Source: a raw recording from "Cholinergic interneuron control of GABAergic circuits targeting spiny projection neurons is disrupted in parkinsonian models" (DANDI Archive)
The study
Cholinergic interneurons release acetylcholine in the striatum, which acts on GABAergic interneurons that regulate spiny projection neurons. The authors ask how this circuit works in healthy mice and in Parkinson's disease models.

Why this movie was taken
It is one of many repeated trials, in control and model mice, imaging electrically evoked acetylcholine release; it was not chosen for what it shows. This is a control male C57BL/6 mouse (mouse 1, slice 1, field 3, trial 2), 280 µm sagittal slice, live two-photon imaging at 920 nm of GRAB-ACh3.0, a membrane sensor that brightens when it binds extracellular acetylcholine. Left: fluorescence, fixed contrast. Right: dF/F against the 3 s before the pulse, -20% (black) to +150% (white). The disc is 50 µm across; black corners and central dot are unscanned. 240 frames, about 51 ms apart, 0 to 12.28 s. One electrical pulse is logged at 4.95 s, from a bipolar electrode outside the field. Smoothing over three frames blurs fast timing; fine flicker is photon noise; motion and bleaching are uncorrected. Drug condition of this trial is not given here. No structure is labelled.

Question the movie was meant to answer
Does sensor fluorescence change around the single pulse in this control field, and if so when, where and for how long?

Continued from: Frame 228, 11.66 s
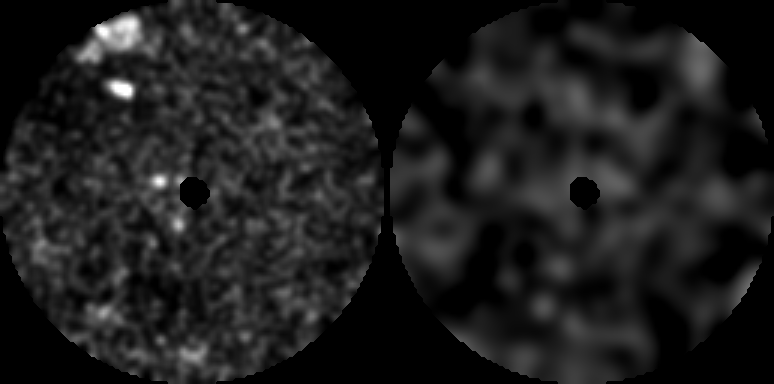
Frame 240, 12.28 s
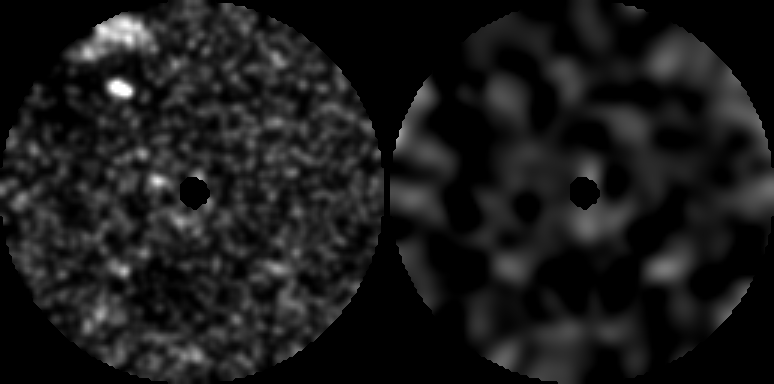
The neuropil ends the recording at rest, 7.3 s after the pulse, and the interneuron axons produce no further detectable acetylcholine transient. Average GRAB-ACh3.0 dF/F ends a few percent below baseline, in line with slow bleaching. Raised patches near one edge at 11.97 and 12.07 s shift or fade by 12.18 s, so they do not establish local release. The stronger patchiness at 12.28 s is probably noise, since the last frame has no later neighbour to smooth with. The presumed cell body remains dim and the bright spots keep their places.

Across the movie, this field gives one clear response: sensor occupancy rises field-wide within about 100 ms of the pulse, peaks at about 94% at 5.04 s, roughly halves every 200 ms, and is within 5–7% of rest by about 1 s, with a residue of a few percent until about 7.5 s. One synchronous release, followed by cholinesterase clearance and sensor unbinding, could explain this. The movie cannot separate those steps, nor show whether the pulse drove cholinergic axons directly or through other inputs.

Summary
Striatal cholinergic interneurons release acetylcholine from widely branched axons. GRAB-ACh3.0 reports what reaches the membranes of sensor-bearing cells, until cholinesterase clears the transmitter and the sensor unbinds. From 0 to about 4.8 s the neuropil rested: sensor patches came and went around baseline without a coherent rise, although tonic release too small or too scattered to detect could have continued. A 6% fall in average signal over the first 1.5 s, and a drift to about -3% by the end, are probably bleaching, since other control fields show both.

Around the pulse logged at 4.95 s, many axons probably released together. Average dF/F was about 43% at 4.93 s (about 70% in the inner field, 25% in the outer), 85% at 4.98 s and 94% at its peak at 5.04 s. The faint rise at 4.88 s is probably this response smeared earlier by smoothing, and the centre-first pattern reflects scan timing, because it recurs in other control fields. Occupancy then fell at once, to 81% at 5.09 s, 60% at 5.19 s, 43% at 5.29 s and 17% at 5.50 s, roughly halving every 200 ms. It was about 6% by 5.86 s, left a residue of 2–5% until about 7.5 s, and stayed at or slightly below baseline from about 8.5 s to 12.28 s, with no second transient or rebound.

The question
Yes: fluorescence rises clearly around the single pulse. The rise begins within about one frame of 4.95 s (4.88–4.98 s) and peaks at about 5.04 s; allowing for smoothing, the first full scan after the pulse is already near maximum. It fills nearly the whole 50 µm field, including the dim presumed cell body, which rises by nearly the same fraction as the neuropil. The exceptions are the brightest spot, much of the edge patch and an area over bright spots beside that cell body. The response halves by about 5.27 s, is near the noise of single patches by 5.5 s, and is within 5–7% of baseline on average from 5.86 s.

The movie answers presence, extent and approximate duration clearly, but onset and local origin only partly, because smoothing and noise hide them. Whether the residue after 6 s is acetylcholine is uncertain. One trial with an unstated drug condition cannot show the mechanism, the reliability or any difference from parkinsonian mice.

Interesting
1. The neuropil shows no detectable spontaneous transient in almost 5 s before the pulse or 6 s after the response, and brief raised patches do not recur at the same sites more often than chance. Tonic release may be too sparse or asynchronous, or these axons may be quiet. I am confident that nothing near evoked size occurred, but unsure why. Recording an interneuron while imaging, with spike-triggered averaging, would test this.

2. The brightest spot, the core of the edge patch and some bright spots beside the presumed cell body respond weakly (the first two by less than 10%), while the thin line near the edge brightens fully. The weak ones may hold autofluorescent material, such as lipofuscin, or sensor that acetylcholine cannot reach; the line is probably a sensor-bearing process. I am fairly confident of the weak responses, but not of their identity. Emission spectra, sensor-negative slices and saturating acetylcholine would separate these.

3. The decay is smooth, with no late shoulder, which suggests one brief release. In other striatal slices a cholinesterase-inhibiting drug lengthened single-pulse GRAB-ACh3.0 signals without changing their peak [PMC13449880], so clearance probably helps set this decay. Confidence is moderate, since slow unbinding could mask weak later release. Repeated trials with and without a cholinesterase inhibitor, and with nicotinic or muscarinic antagonists, would test clearance, recruitment through other inputs and autoreceptor restraint.

